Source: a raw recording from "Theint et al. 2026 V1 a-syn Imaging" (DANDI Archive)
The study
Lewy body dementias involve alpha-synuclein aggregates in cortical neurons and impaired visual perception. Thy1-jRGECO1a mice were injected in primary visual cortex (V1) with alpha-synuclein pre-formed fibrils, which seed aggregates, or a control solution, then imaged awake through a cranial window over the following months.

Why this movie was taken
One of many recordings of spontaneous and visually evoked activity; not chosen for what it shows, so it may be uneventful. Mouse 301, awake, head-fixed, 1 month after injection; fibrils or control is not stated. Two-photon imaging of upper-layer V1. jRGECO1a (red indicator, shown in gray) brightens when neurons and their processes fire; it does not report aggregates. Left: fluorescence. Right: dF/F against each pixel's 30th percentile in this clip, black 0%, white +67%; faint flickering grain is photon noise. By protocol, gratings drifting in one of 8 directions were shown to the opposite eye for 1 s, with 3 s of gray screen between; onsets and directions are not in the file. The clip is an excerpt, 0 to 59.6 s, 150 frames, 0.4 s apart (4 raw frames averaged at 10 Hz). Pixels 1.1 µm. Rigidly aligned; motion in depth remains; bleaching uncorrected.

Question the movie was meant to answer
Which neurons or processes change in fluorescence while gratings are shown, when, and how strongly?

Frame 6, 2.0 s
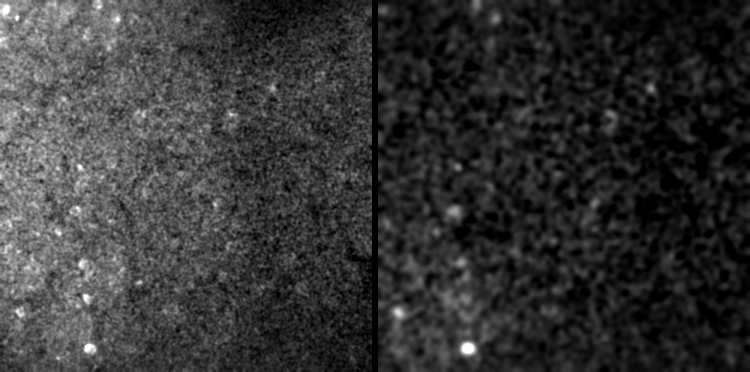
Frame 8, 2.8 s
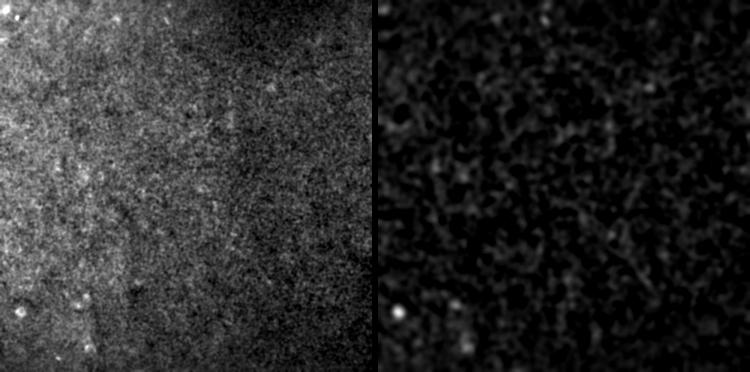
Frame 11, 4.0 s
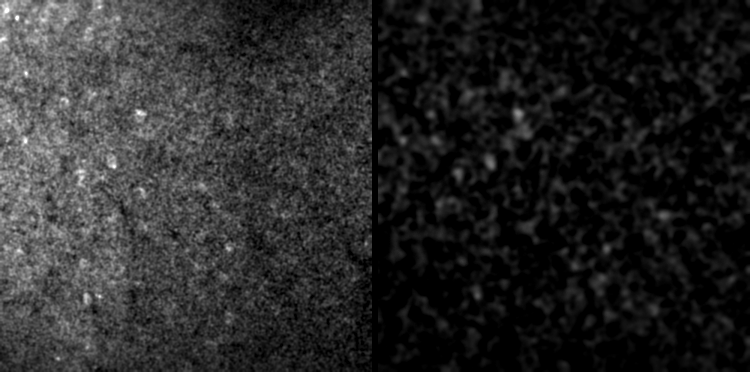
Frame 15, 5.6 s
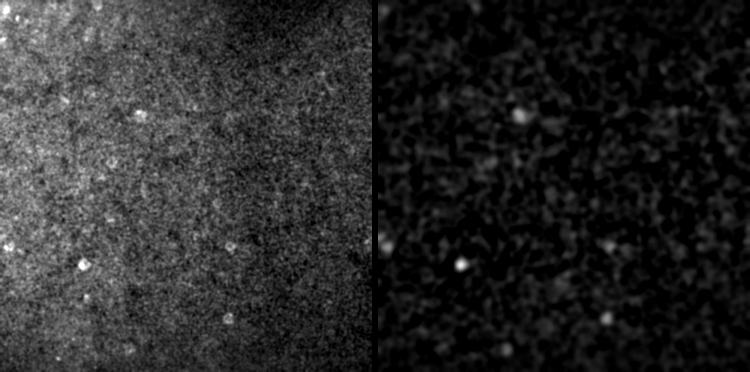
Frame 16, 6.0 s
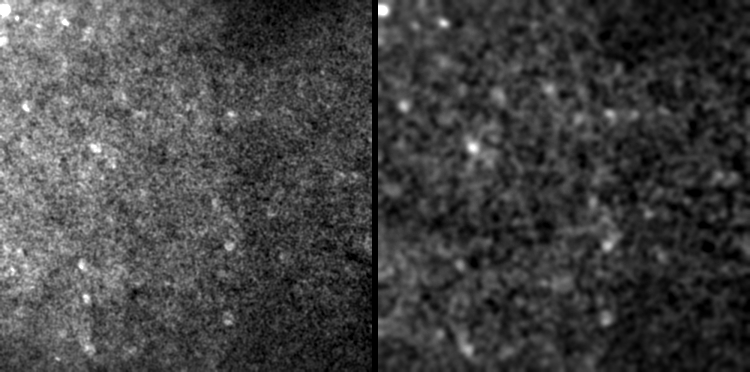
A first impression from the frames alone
A separate set of neurons may fire when the grating ends, on some presentations only. The notes treat firing between lifts as irregular. However, scattered groups appear about 1.2-1.6 s after onset, when a 1 s grating would have just ended: about 3.2, 11.2-11.6, 31.2-32.0, 35.6 and 43.2-43.6 s. One upper-left cell is conspicuous at 11.6, 35.6 and 47.6 s, each 1.6 s after an inferred onset. The right-edge site is clear at 11.2-11.6 and 47.6 s. The same phase is almost silent at 15.2 and 27.2 s. Two volleys recur about 32 s apart (3.2 and 35.6 s; 11.2 and 43.2 s), with partly different cells. This would fit offset or gray-onset responses that depend on which grating ended, rather than purely spontaneous firing. Counter-example: the upper-left cell also fires at 49.2 s, late in gray.

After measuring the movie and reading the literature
A few neurons fire when the grating disappears
In one minute from one mouse, about 6 to 9 of 129 visual-cortex cells tended to brighten just after the inferred end of a striped pattern, on some trials only, and the tests did not show that this depends on which pattern had just ended.

In visual cortex some neurons fire when a stimulus vanishes. The first reader suspected this here, with the active cells depending on which grating had ended. The first half is partly right; the second was tested without support, by a test too weak to exclude it.

What speaks against it comes first. Events overall are no more frequent at the inferred grating end (68 against 63 expected). A population-average rise appears only when neuropil is subtracted (p=0.002; 0.95 without). Dropping five grating cycles, including most the reader named, leaves 4 cells against 3 at another gray frame. Neither of two other grating movies shows it clearly. The two volley pairs said to recur 32 s apart do not resemble each other (r=-0.29 and -0.02).

A small effect remains. Brightness rises every 4.0 s, so a 1 s grating should end near 2.9 s in each cycle. Compared only with other gray frames, 9 of 129 cells prefer the frame just after (p=0.0003 against a null keeping shared volleys, about 0.002 corrected); without neuropil subtraction 6 do (p=0.025, about 0.18 corrected). The strongest support is held-out: offset preference measured in odd gratings predicts that in even ones (r=0.43-0.44 with or without subtraction; at most 0.23 at other frames), and the top cells of one half keep it in the other (p<=0.001). Spontaneous activity in this mouse shows no such excess (2 of 191).

Of three named sites, the upper-left cell is supported, though it also fires off-phase; the right-edge site is only suggestive; the strong soma also fires at onset and so is not separate. Several of the 9 cells are quiet during the grating, so release from suppression may contribute. The cell at (82,265), silent in gratings and mostly active later in gray, illustrates this.

Onset firing repeats after 8 gratings (r=0.29, z=6.3), so the directions evidently ran in a fixed order. Offset firing does not repeat (r=-0.25 in the 9 cells). But cells responding on half their preferred gratings would be detected only 45% of the time.

Averaging four raw frames blurs offset timing to 0.4 s and could mix late onset with offset responses, but would not give single cells a held-out preference.

I judge real offset locking about 70% likely in this movie, direction dependence about 15%. Cause is untested: offsets are not logged, and running and eye movement are unmeasured. OFF responses in layers II-III are known (PMC2441438), leaving only the setting as new. The source paper was unavailable, and nothing links this to alpha-synuclein.

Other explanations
1. Release from grating suppression, with resumed firing at gray return. For: most of the 9 cells sit low in the grating; the cell at (82,265) is silent through gratings and mostly ramps up later in gray. Against: onset+3 beats later gray frames. About half of the 70%; not separable here.
2. Spontaneous firing matched by eye. For: no excess in total events, weak outside the reader-named cycles, no clear repeat. Against: held-out consistency, and the spontaneous control lacks the excess. About 17%.
3. Neuropil over-subtraction. It explains the population p=0.002 (0.95 at coefficient 0). Against it as the whole effect: 6 cells and r=0.44 persist with no subtraction. About 8%.
4. Prolonged or second onset response. It explains the strong soma at 42-44 s and perhaps its 10.0/11.2 s pair; not the upper-left cell, with no events in the two onset bins.
5. Running, arousal or eye movement: not measured. Depth motion: sharpness falls at onset and recovers, compatible with neuropil haze; not excluded. About 5% for items 4-5 as the whole effect.

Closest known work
Nearest opened: PMC2441438 (passages). Same: layer II-III visual-cortex populations show OFF responses to stimulus end. Differs: ferret, stationary luminance squares, dye and spikes. What is left as new is only the setting (mouse, drifting gratings, jRGECO1a), not the phenomenon. Also opened: PMC10849505, mouse V1 layer 2/3 gratings with gray periods included in its selectivity analysis, sequence learning; PMC8643497, alpha-synuclein seeding and cortical calcium imaging, no grating-offset analysis in the passages returned; PMC7092962, grating responsiveness by depth, no match for 'offset'; PMC7540924, superior colliculus, no match for 'offset'; PMC13585280, V1 encoding manifolds from drifting gratings, no offset result in the passages returned. Not opened: PMC9072422 (ON/OFF domains in mouse V1, abstract opening only). PMC6948932 was unavailable. Cortical OFF responses are also established knowledge.

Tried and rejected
Whole-population offset volley: absent in counts, neuropil-dependent in rises. Direction dependence by lag 8: negative, underpowered. Volley pairs 32 s apart: do not match. Same-orientation lag 4 at onset+3: p=0.25. Phase-locked lateral shift: at most 0.05 px. The first per-cell test against all phases (11 cells p<0.01) was replaced because grating suppression biases it. My earlier statement that equal sets of onset cells would have shown tuning (median z 3.6) is withdrawn as a power argument: onset cells are more reliable. Processing: 10 Hz data averaged by 4 and a 10-frame cycle blur offset timing to about 0.4 s and fix one sampling phase; this could merge a late onset response with an early offset one but would not create the held-out preference for single cells. I used the left panel, not the right panel's dF/F, so its 30th-percentile baseline and clipping play no part. The 59.6 s excerpt limits each direction to at most two showings. rec_16235940 and rec_16235861 were not opened (both spontaneous).

